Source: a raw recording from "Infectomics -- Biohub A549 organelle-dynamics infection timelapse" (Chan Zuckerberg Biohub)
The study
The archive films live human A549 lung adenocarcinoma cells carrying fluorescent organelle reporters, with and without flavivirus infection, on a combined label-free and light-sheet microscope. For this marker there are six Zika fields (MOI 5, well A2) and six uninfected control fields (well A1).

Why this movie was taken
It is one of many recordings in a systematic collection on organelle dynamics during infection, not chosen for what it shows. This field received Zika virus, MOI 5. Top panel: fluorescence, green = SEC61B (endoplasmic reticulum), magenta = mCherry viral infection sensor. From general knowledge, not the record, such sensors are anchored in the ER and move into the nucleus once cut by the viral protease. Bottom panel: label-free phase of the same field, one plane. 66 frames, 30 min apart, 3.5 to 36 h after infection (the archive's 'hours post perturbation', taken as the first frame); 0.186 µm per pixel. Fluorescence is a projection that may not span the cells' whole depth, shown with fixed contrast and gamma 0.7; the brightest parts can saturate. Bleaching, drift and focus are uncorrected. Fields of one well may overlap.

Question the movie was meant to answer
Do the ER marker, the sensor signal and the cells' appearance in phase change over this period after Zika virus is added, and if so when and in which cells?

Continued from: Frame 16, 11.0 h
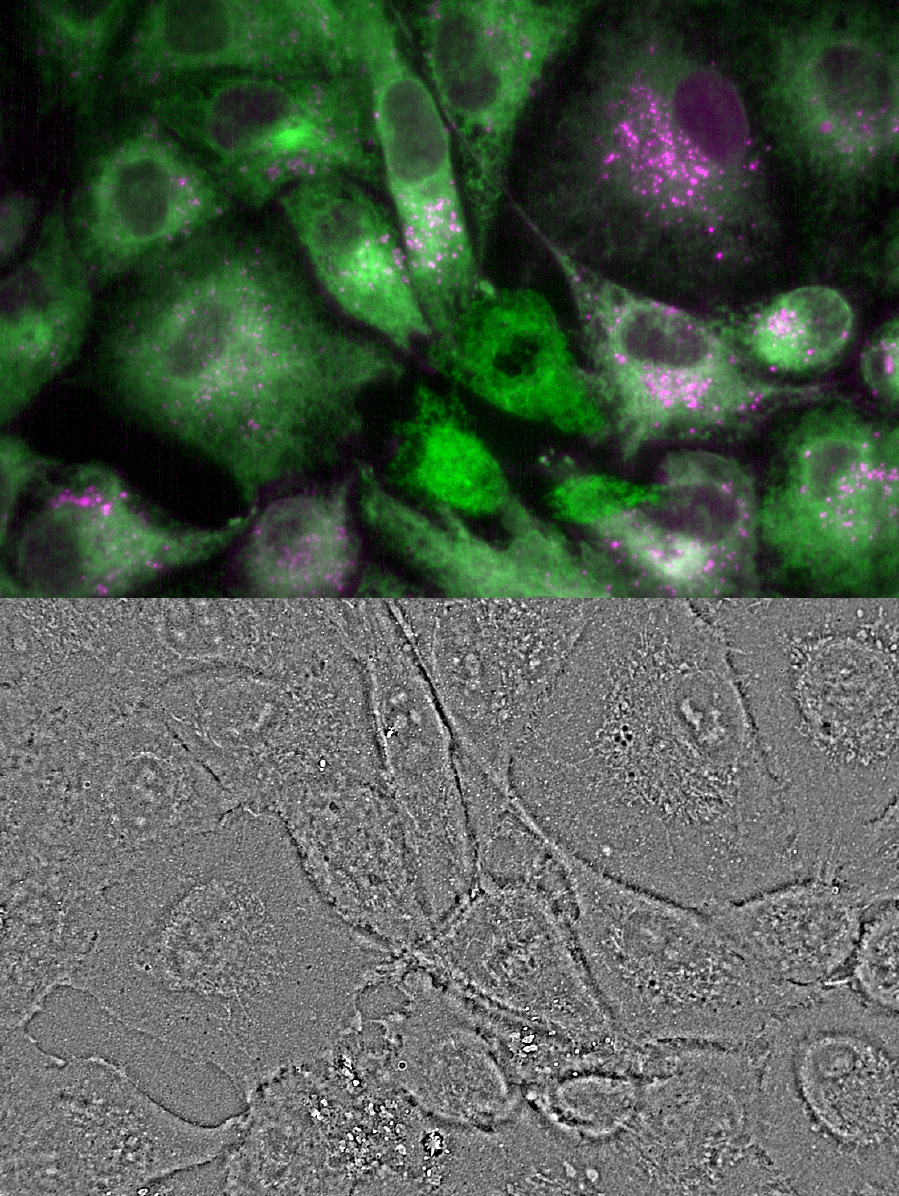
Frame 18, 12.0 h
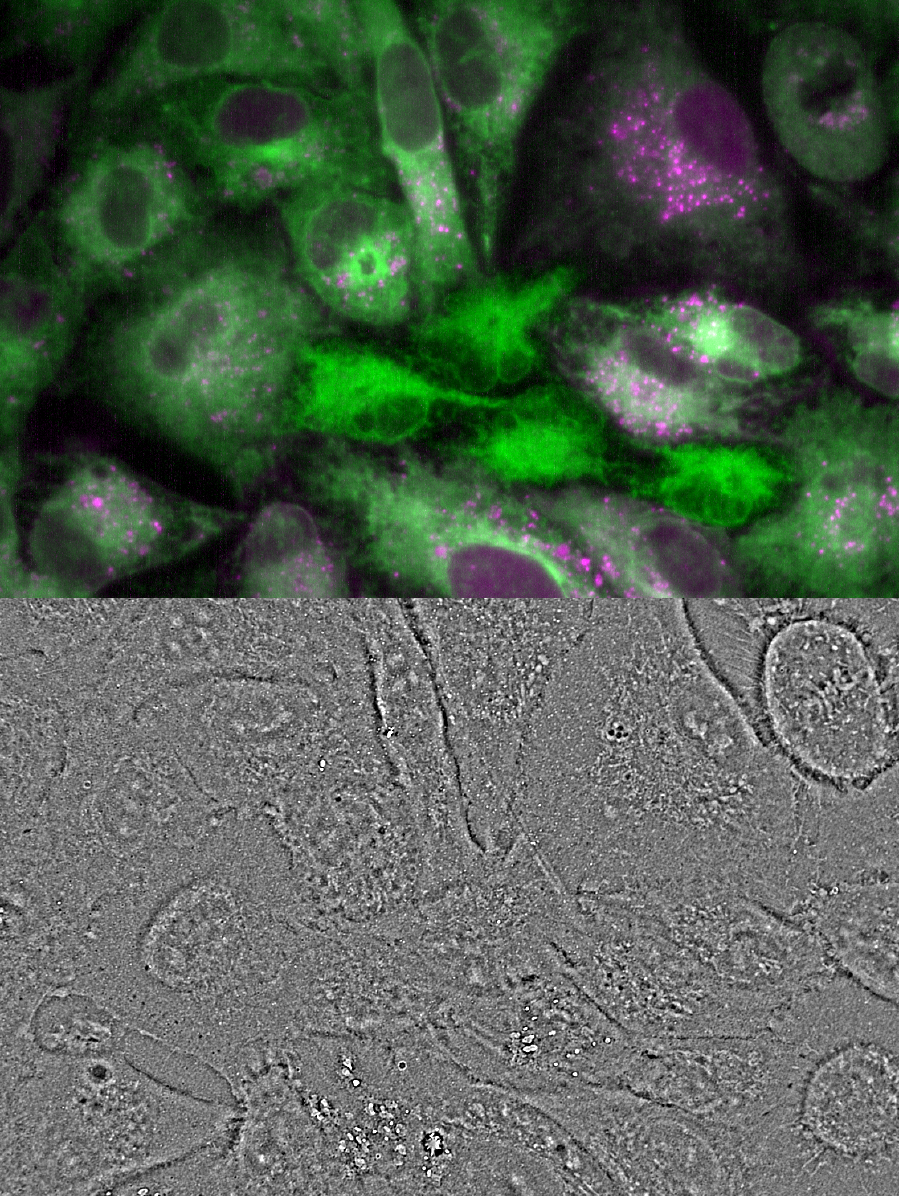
Viral protease activity may now extend beyond the puncta-rich cell. That cell keeps its nuclear sensor, while a large nucleus enters from the bottom edge at 11.5 h already strongly tinted; its own baseline is unknown. Both cells stay flat, fitting early infection without cytopathic effect. The upper-left cell's nucleus stands out by 12.0 h mainly because ER haze over it thins: its sensor rises by only about a quarter from a very low level, so it is not yet a good candidate.

The junction cell has divided, supporting the reading that its ragged dark centre held chromosomes: four SEC61B-rich cells replace three by 11.5 h, then spread with nuclear envelopes re-formed. An ER-filled thread links two, perhaps a cytokinetic bridge, though sister pairs are uncertain. The upper-right cell rounds between 11.5 and 12.0 h around an irregular SEC61B-poor centre, leaving retraction fibres, so it is probably entering mitosis.

The oval cell between the large left cell and the upper elongated one now lies at the middle of the group; it is the 'central cell' from here on, the earlier one having moved to the bottom edge. Its ER tightens into a juxtanuclear ring encircled by puncta. A replication compartment could look like this, but so could ER around the centrosome, and its nucleus remains largely dark.

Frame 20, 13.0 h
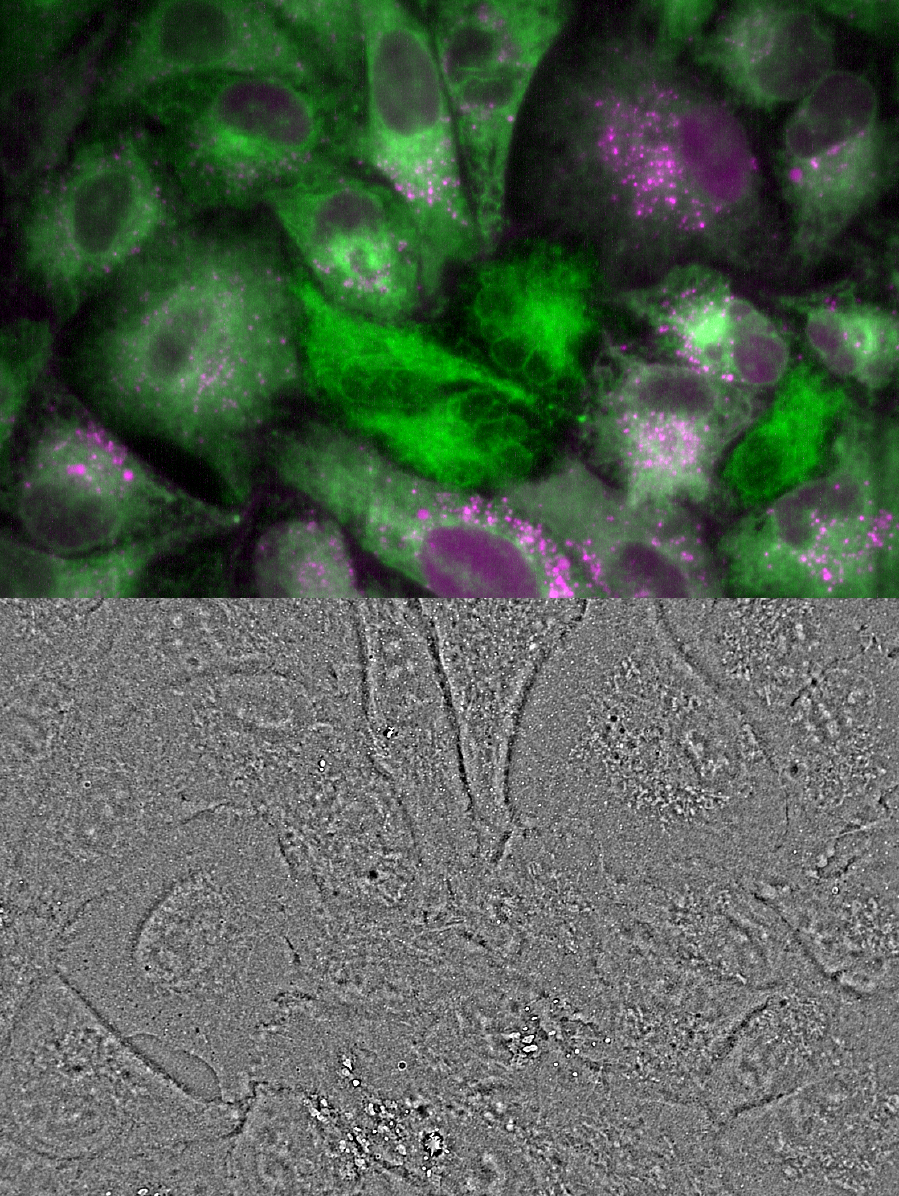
Sensor still sits in the nuclei of the puncta-rich and bottom cells, supporting sustained protease cleavage, while the upper-left nucleus is less uniformly tinted at 13.0 h and stays provisional. A new candidate appears in the right-hand cell with a dense juxtanuclear SEC61B mass: its pale oval nucleus at 12.5 h becomes a compact, clearly tinted body at 13.0 h. Cleavage could do this, but so could nuclear reshaping or focus. That ER mass was already there, so it cannot be dated to the sensor change.

The upper-right cell divides, confirming mitosis: two cells with separate nuclei replace it by 12.5 h and flatten by 13.0 h. The SEC61B-rich daughters spread, one crawling to the right. ER now outlines several round lobes in two of them, possibly lobed nuclei or micronuclei after faulty division, or vacuoles.

The central cell's ER ring loosens, weakening the replication-compartment reading. No cell shows cytopathic collapse.

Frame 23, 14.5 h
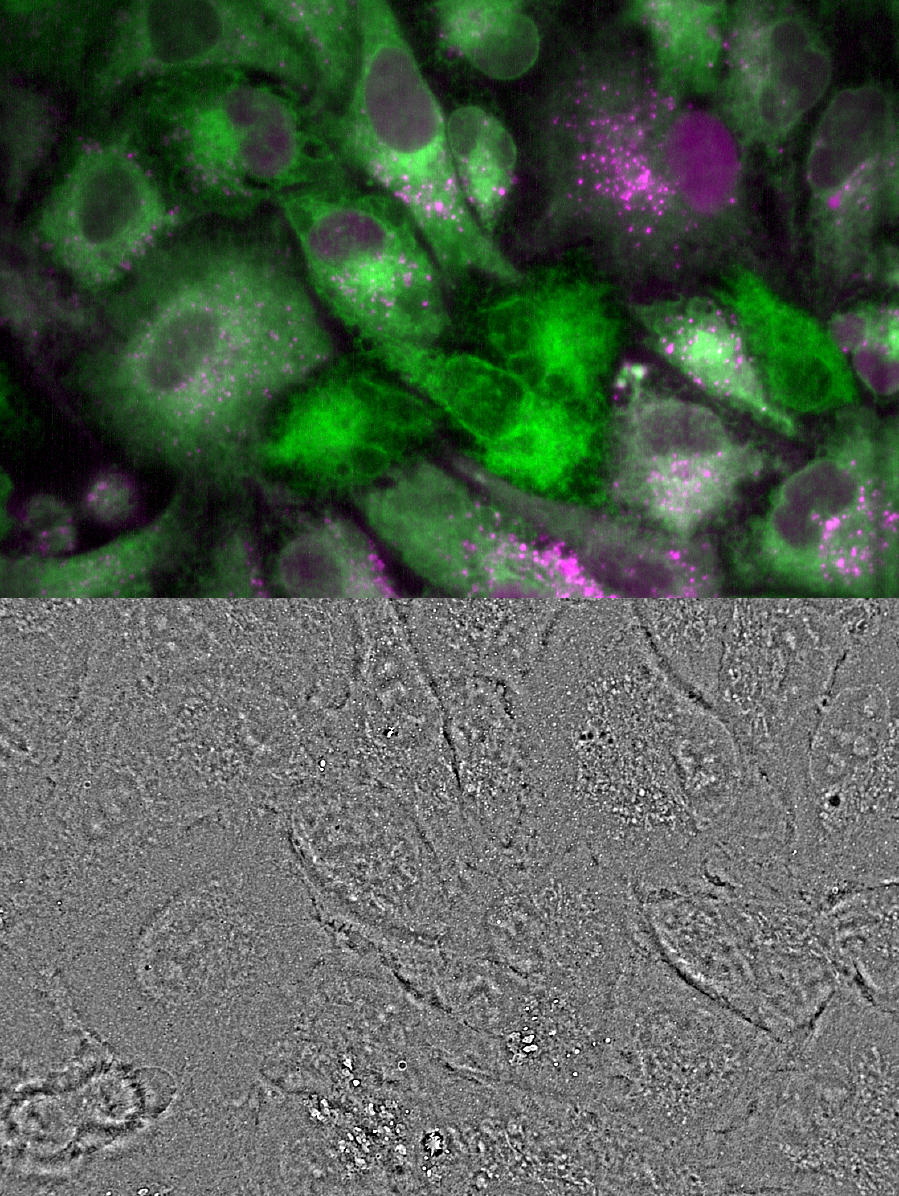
Viral protease activity looks increasingly likely in the puncta-rich upper cell: its nuclear sensor keeps accumulating and, by 14.5 h, fills the nucleus at about twice its 10 h level, more strongly than in any other visible cell. The cell stays flat, so cleavage is probably proceeding without cytopathic collapse. The bottom cell's nucleus stays tinted until it leaves the field. The right-hand candidate weakens: its tinted nucleus shrinks from view by 14.0 h as an SEC61B-rich neighbour moves alongside, perhaps covering it. The central nucleus is still fainter, but its sensor climbs by about 40% from 13.0 to 14.5 h, as fast in proportion as in the puncta-rich cell, while its ER ring fills in to a broader, softer juxtanuclear patch about 6 µm across. That pairing keeps a replication compartment possible, though not proven.

Meanwhile, the right-hand member of the upper elongated pair divides: it rounds around an irregular SEC61B-poor centre at 13.5 h, then two daughters separate. The lower-left cell contracts and becomes two rounded, puncta-bearing bodies by 14.5 h, probably also dividing. One SEC61B-rich daughter stretches diagonally, then shows a single oval nucleus, so lobed nuclei do not affect all these daughters.

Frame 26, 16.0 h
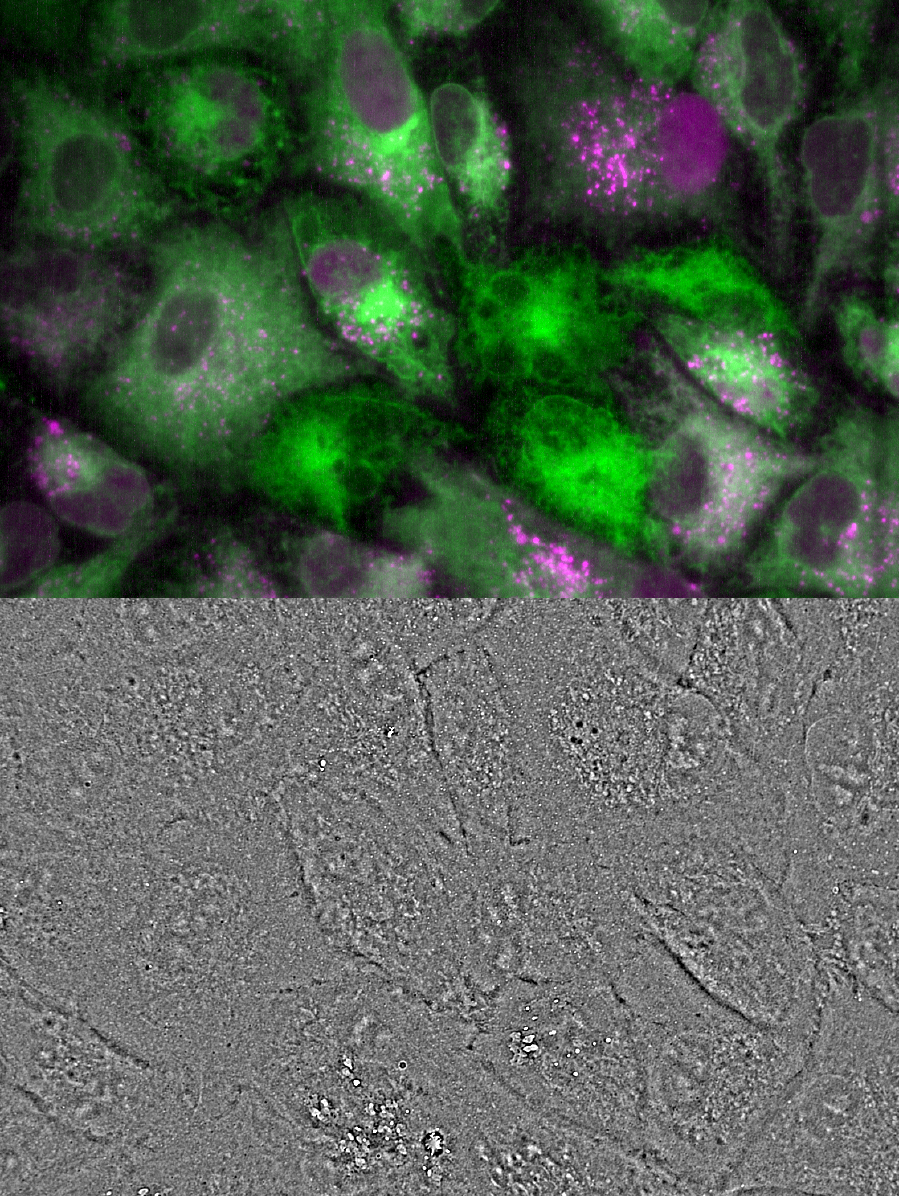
Viral protease activity remains most convincing in the puncta-rich upper cell, whose nucleus stays strongly filled with sensor in every frame and is still brightening while the cell remains flat. Cleavage product is therefore accumulating without visible cytopathic effect.

Two more cells are now following. The central cell's juxtanuclear ER condenses from a soft patch at 14.5 h to a compact, puncta-encircled mass by 15.0 h, nearly 8 µm across at 16.0 h. The upper elongated cell also gathers SEC61B into a dense cap against its nucleus by 15.0 h. Nuclear sensor rises in both by roughly a third over the interval and has about doubled since 12 h in the central cell, which the dark nucleus of the large left cell does not do. Elsewhere, Zika concentrates ER into perinuclear clusters that hold viral nonstructural proteins (PMC10754076), so replication compartments are a fair reading. SEC61B-rich daughters with dark nuclei have similar dense centres, however, so ER packed around the centrosome is not excluded.

The lower-left rounded bodies respread into flat cells with separate nuclei, confirming division; their weak sensor tint is not yet evidence of infection. Round ER-outlined lobes persist in two SEC61B-rich daughters, favouring lobed nuclei or micronuclei over transient vacuoles.

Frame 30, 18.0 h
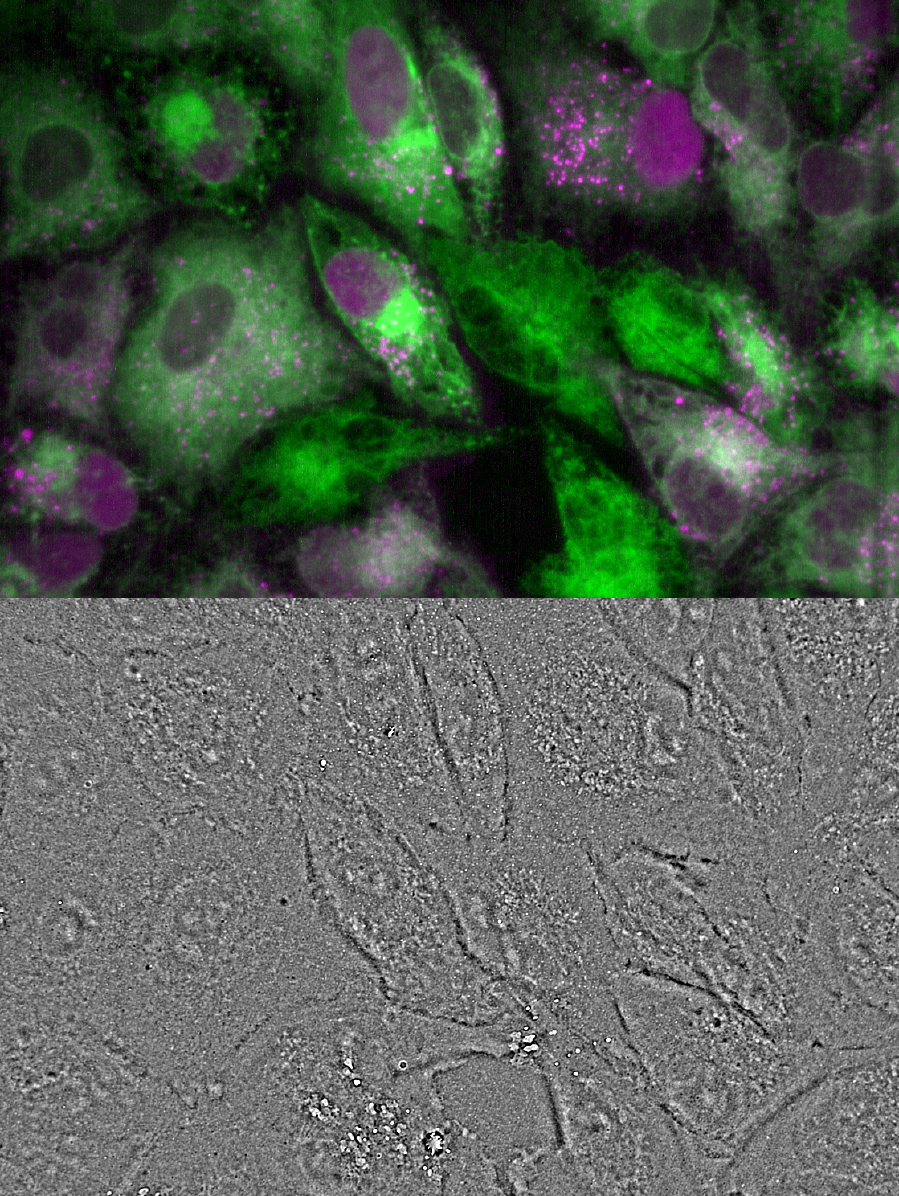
Viral protease activity now probably reaches the central, upper elongated and lower-left cells. The central nucleus keeps filling with sensor from 16.5 to 18.0 h, to about three times its 12 h level, while compact SEC61B-bearing ER stays pressed against it. In the lower-left pair born around 14.5 h, both nuclei fill by 18.0 h; in the inner one nuclear sensor rises by about three quarters from 16.0 h, beside rounded ER encircled by puncta. Sisters switching on together suggests that their mother was already infected. The upper-left cell's ER also condenses into a rounded mass by 17.0 h beside its patchily tinted nucleus. Pairing a lasting ER mass with nuclear sensor strengthens the replication-compartment reading. By contrast, the SEC61B-rich daughter beside the central cell keeps a dark nucleus and its dense centre spreads out by 18.0 h. The puncta-rich cell, strongest in nuclear sensor, shows no clear mass yet, though its SEC61B is so weak that one could be missed.

The puncta-bearing bottom cell surges inward by 17.5 h, then vanishes within 30 minutes, leaving a sharp-edged gap. Abrupt retraction or rounding beyond the field fits; detachment or death cannot be excluded. The refractile granules among its puncta leave with it, so those were cellular.

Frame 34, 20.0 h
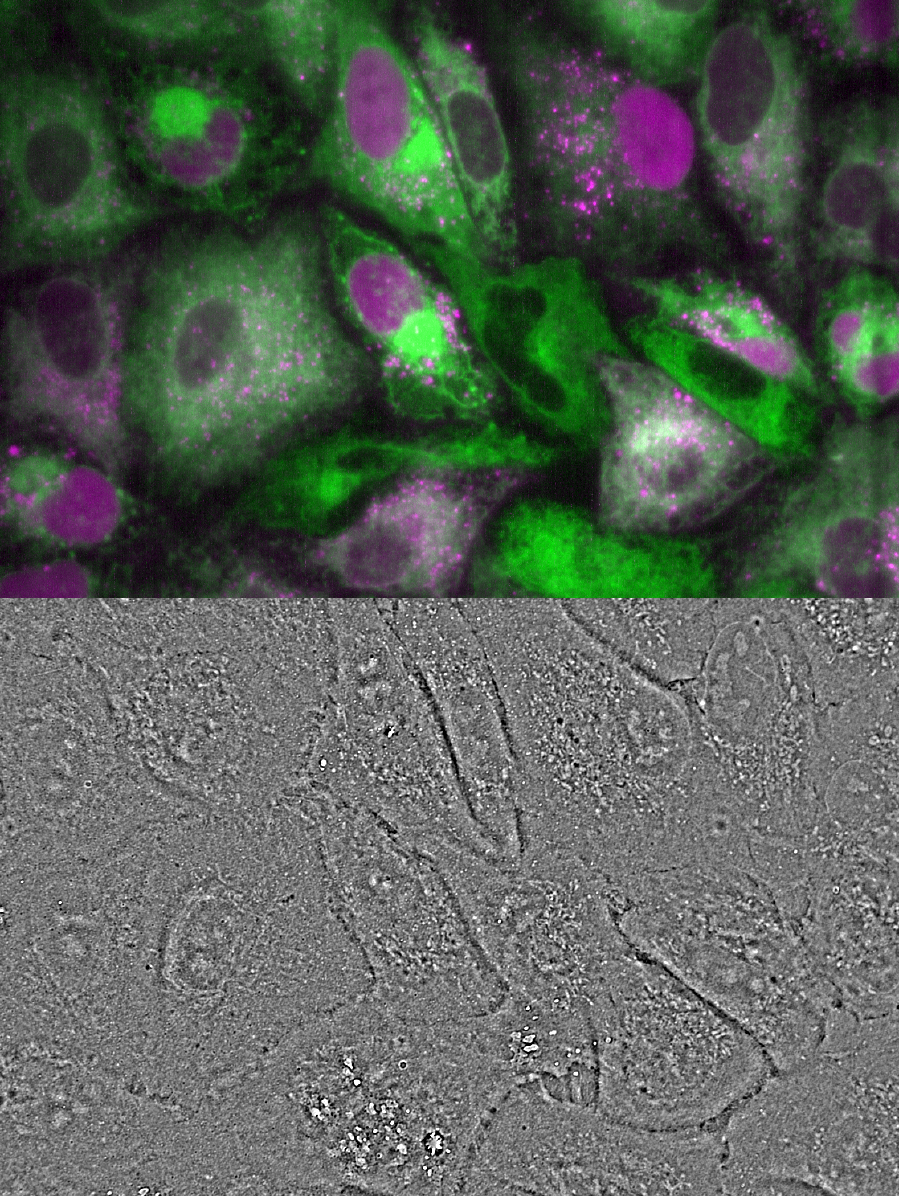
Infected cells appear to be packing ER into compact juxtanuclear bodies as viral protease activity spreads. In the upper-left cell the SEC61B-rich mass becomes rounder and smoother, 8 to 9 µm across, and the sensor-tinted nucleus curves around it by 20.0 h. The upper elongated cell's ER tightens into a similar body, and the central cell keeps its own beside a sensor-filled nucleus. The puncta-rich cell now joins them: despite very weak SEC61B, a faint rounded patch about 6 µm across stands out beside its nucleus, among its puncta. These bodies probably house replication, but SEC61B alone cannot show viral RNA.

New candidates are the puncta-bearing cell behind the right-hand SEC61B-rich one, whose nucleus becomes clearly tinted from 19.0 h, and the right-edge cell by 19.5 h; nuclei coming into view may contribute, and a small field-wide sensor step at 18.5 h is too weak to explain them. The lower-left nucleus gains another 40% from 18.0 to 20.0 h. Two neighbouring SEC61B-rich cells keep dark nuclei, one strikingly lobed, so high ER expression is not driving the sensor change.

The gap nearly closes as a neighbour crawls in, while the bottom SEC61B-rich cell withdraws and becomes briefly refractile at 19.0 h, perhaps rounding; its fate is unresolved.

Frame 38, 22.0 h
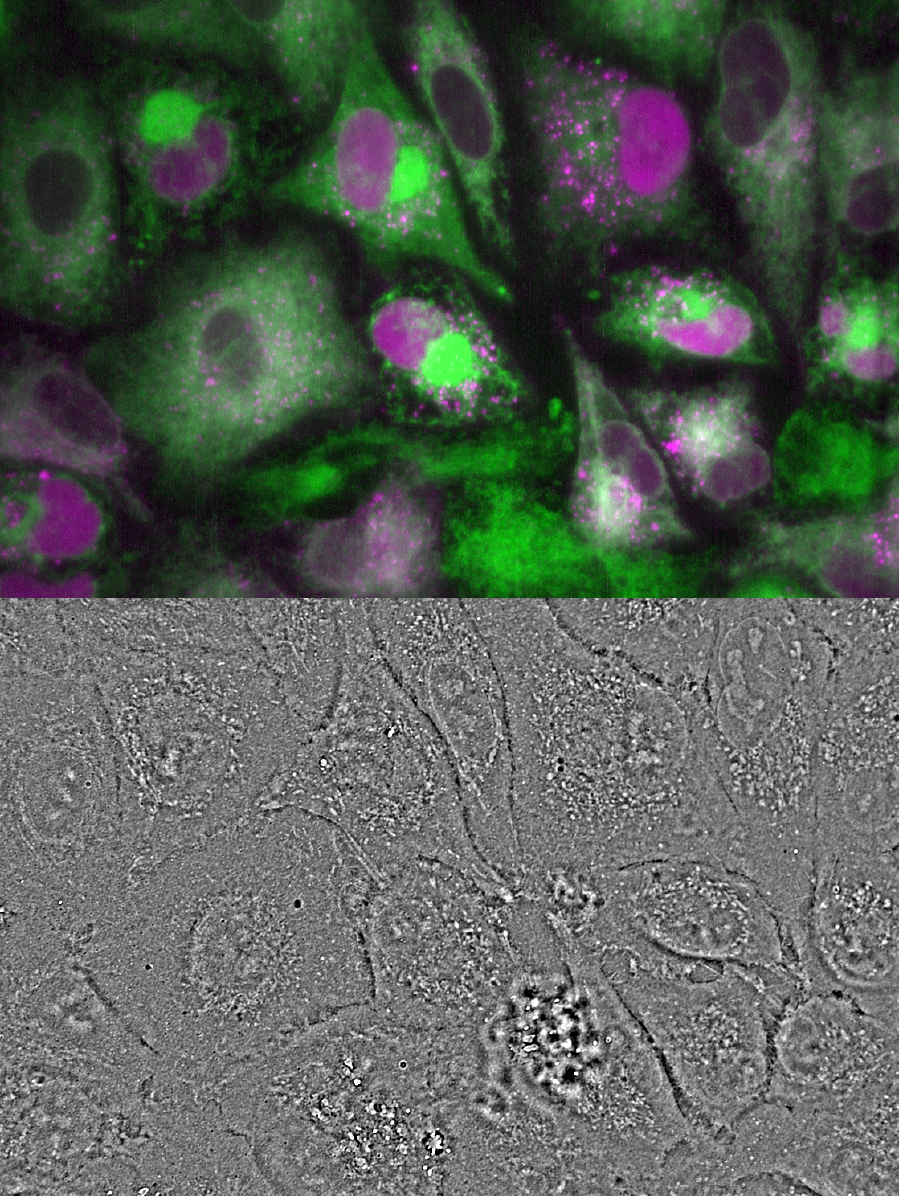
One SEC61B-rich cell probably dies by apoptosis within 30 minutes. The lobed-nucleus cell beside the central one is still flat at 21.5 h. By 22.0 h its ER sheet is gone, leaving small SEC61B-bearing fragments and, in phase, a cluster of bleb-like bodies. Its nucleus never gained sensor, but its sensor expression was so low that infection cannot be ruled out. Faulty division, suggested by its lobed nucleus, is another possible cause.

Meanwhile, the lower-right cell divides: it rounds around an ER-free centre at 20.5 h, and two daughters with re-formed nuclei appear by 21.0 h and respread. Their weak nuclear tint is not convincing cleavage.

Protease activity gains support in the puncta-bearing right-hand cell. Its nucleus fills with sensor and curves around juxtanuclear ER as its SEC61B-rich neighbour moves away, so unmasking alone is less likely. The central cell's ER body grows rounder and denser, indenting the sensor-filled nucleus, while its peripheral ER becomes sparser, suggesting membrane is being drawn inward. Cells with strong nuclear sensor remain attached.

